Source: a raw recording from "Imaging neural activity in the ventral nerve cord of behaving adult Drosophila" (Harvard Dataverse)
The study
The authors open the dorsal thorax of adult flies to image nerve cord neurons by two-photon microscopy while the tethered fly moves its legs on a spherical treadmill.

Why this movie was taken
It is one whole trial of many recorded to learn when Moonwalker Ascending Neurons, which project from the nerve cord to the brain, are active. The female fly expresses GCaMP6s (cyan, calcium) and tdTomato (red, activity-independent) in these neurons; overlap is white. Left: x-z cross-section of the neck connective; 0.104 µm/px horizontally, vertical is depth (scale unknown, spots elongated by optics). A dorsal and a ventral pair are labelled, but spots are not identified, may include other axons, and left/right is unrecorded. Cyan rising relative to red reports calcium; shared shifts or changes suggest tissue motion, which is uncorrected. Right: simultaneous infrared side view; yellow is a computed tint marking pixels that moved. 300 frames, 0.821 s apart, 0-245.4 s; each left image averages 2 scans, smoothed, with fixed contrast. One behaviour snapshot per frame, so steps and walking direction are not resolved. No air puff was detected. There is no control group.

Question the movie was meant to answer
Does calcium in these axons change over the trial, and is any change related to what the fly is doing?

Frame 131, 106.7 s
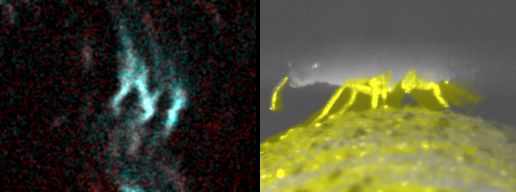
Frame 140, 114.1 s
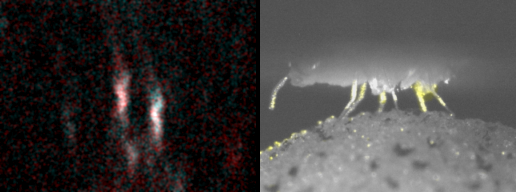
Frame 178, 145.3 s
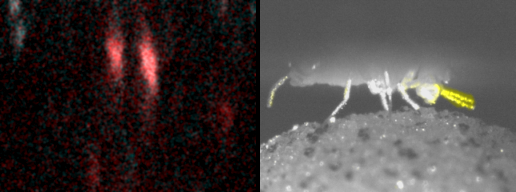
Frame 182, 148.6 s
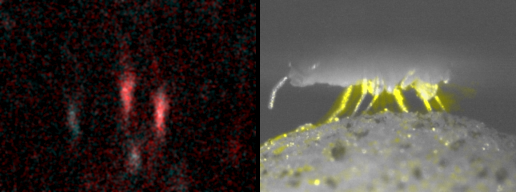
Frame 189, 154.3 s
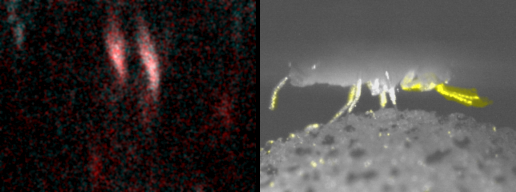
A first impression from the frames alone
Several rises start at a momentary slowing of the treadmill, as a change of walking direction would look. At 90.3 s the treadmill stops, and at 92.8, 110.0, 135.5, 190.5 and 220.0 s calcium rises with the treadmill slow, weakly turning or just restarting; at 135.5 s vigorous movement resumes in the next sample. A ball passing through zero speed between forward and backward walking would look like this. Because the wider moonwalker set is tied to backward walking, reversal is a specific guess that could explain why some walking has high calcium and other, similar-looking walking has none. Direction cannot be seen here. The slowing at 148.6 s brought no rise, and the rises at 57.5 and 181 s came without obvious slowing.

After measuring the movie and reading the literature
Nerve signal rises do not mark walking reversals
In one fly, some calcium rises in these neck nerve fibres do fall where the ball slows, but only 5 of 13 large rises do so, as often as chance predicts, and where ball rotation could be measured most small opposite rolls brought no rise, so a switch between forward and backward walking is not needed to explain them.

First, what could not be tested: leg push-down, fast walking direction and reversals shorter than one 0.82 s frame need the full-rate video or the ball sensors, which are not available here.

Moonwalker ascending neurons carry signals from the fly's nerve cord to its brain. The first reader saw calcium rises as the ball slowed and guessed that the fly was switching between forward and backward walking.

Five of the six listed rises are clear; 220.0 s is weak, and 110.0 s is a re-rise. Green doubles while red stays steady, so this is not tissue movement, and averaging two scans would not produce it. Slowing is not the rule: 5 of 13 large jumps fall at or just after a slow frame, as expected by shifting the traces (p 0.65). One frame-wise test favours the reader (6 of 26 slow against 14 of 187 vigorous frames, p 0.022, uncorrected). It repeats in none of three other movies, including a second fly.

Ball direction, thought unrecoverable, can be read when the ball is slow by fitting a sphere rotation between snapshots. Of five listed rises with a tracked direction, four keep the usual roll and one, 90.3 s, has a small opposite roll. In three trials of this fly, 19 of 22 opposite rolls brought no rise. Usual-direction rolls brought one in 25 of 67, but that contrast is confounded: opposite rolls occur almost only while stopping, and among stopping frames the difference disappears (3 of 20 against 8 of 32, p 0.50). So a small opposite roll is not enough to produce a rise, and a change of net direction is not needed for one. The opposite rolls are tiny and may be settling, so real backward walking was hardly sampled and is not excluded as a cause at other times.

The source paper offers the likeliest account: these axons are active during rapid back-and-forth ball rotations while six legs push down. A later study reports pushing, and also backward-walking, coding. I infer push-down here; one frame looks like it, while ball height gave no support.

A strand hanging near the presumed abdomen end moves more than usual at 40 of 43 large jumps in three trials of this fly, but about 40-60% of its strongest movements bring no rise. It may simply be carried along by a push. One animal, inferred body part: a lead only.

Verdict: some slow-ball rises exist, at chance frequency; the reversal reading is not supported, and the nearest supported statement is already published.

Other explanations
1. Rise marks a forward/backward switch (about 12% as a general rule, higher for 90.3 s alone). FOR: of five listed rises with tracked direction, 1 (90.3 s, +0.022 rad) rolled opposite; also 154.3 s (+0.022, small rise) and other3 3.3 s (+0.027, 0.29>1.01); MANs code backward walking. AGAINST: 4 of 5 kept the usual sign: 110.0 (-0.102, and -0.170 before), 135.5 (-0.025), 190.5 (-0.305, correlation 0.58), 220.0 s (-0.078); 92.8 s is mainly yaw at correlation 0.52. Opposite rolls >0.02 rad brought a rise in 3 of 22, usual-sign rolls in 25 of 67 (p 0.06). That contrast is confounded: opposite rolls occur almost only while stopping. Among stopping pairs it is 3/20 vs 8/32, p 0.50, and in the main movie 2/4 vs 4/9. So opposite rolling is not sufficient and gives no excess, but direction is not shown to suppress rises. These opposite rolls are small (0.02-0.06 rad) and may be settling, not backward steps, so true backward walking was hardly sampled. A reversal inside 0.82 s would be hidden.
2. Walking restart (15%). FOR: other2 and other3 ball motion climbs before onset; rises at 7/12 and 8/14 usual-sign restarts there. AGAINST: 2/9 in the main movie.
3. Chance overlap of dips and frequent rises: fits the shift tests; can hold together with push-down.
4. Tissue motion: below 3%.
5. Turning: |yaw| vs ratio change r 0.01, 0.17, 0.35; inconsistent.

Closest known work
PMC6197219 (opened), nearest: same neurons and dataset; dMAN events with bimodal fore-aft ball rotation during push-down. Same: the ball may pass briefly through zero speed. Differs: a push, not a change of walking direction. Left as new here: only a check that slowing is at chance and a one-fly strand correlation.
PMC10076225, Chen 2023 (opened): MANs show prominent pushing and backward-walking coding, weaker forward walking.
PMC11446846, Sapkal 2024 (opened): BRK ascending neurons are active in ball-pushing and grooming halts; different cells.
PMC7710706 (abstract only): MDN control of backward walking; different cells.

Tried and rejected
Rises against slowing: at chance in 4 of 4 movies by shift test; frame test positive in 1 of 4. Direction contrast 3/22 vs 25/67: rejected as evidence that direction matters, since it vanishes among stopping pairs. Tracking during fast walking: fails, correlation about 0.2 like unrelated pairs. Ball-edge height for push-down: no consistent relation. Second fly: ratio jumps unrelated to tint in the same left area (r 0.01), but no strand there.
Data handling: each image averages two scans and the video is one snapshot per 0.82 s, so exact onset order, single steps and quick reversals are lost. Averaging cannot create a green rise with steady red. The tint saturates during fast motion, so 'slow' means a reduced moved-pixel fraction, not measured speed. Large jumps were selected by a 0.25 threshold; red at jumps in the second fly changes x0.93.

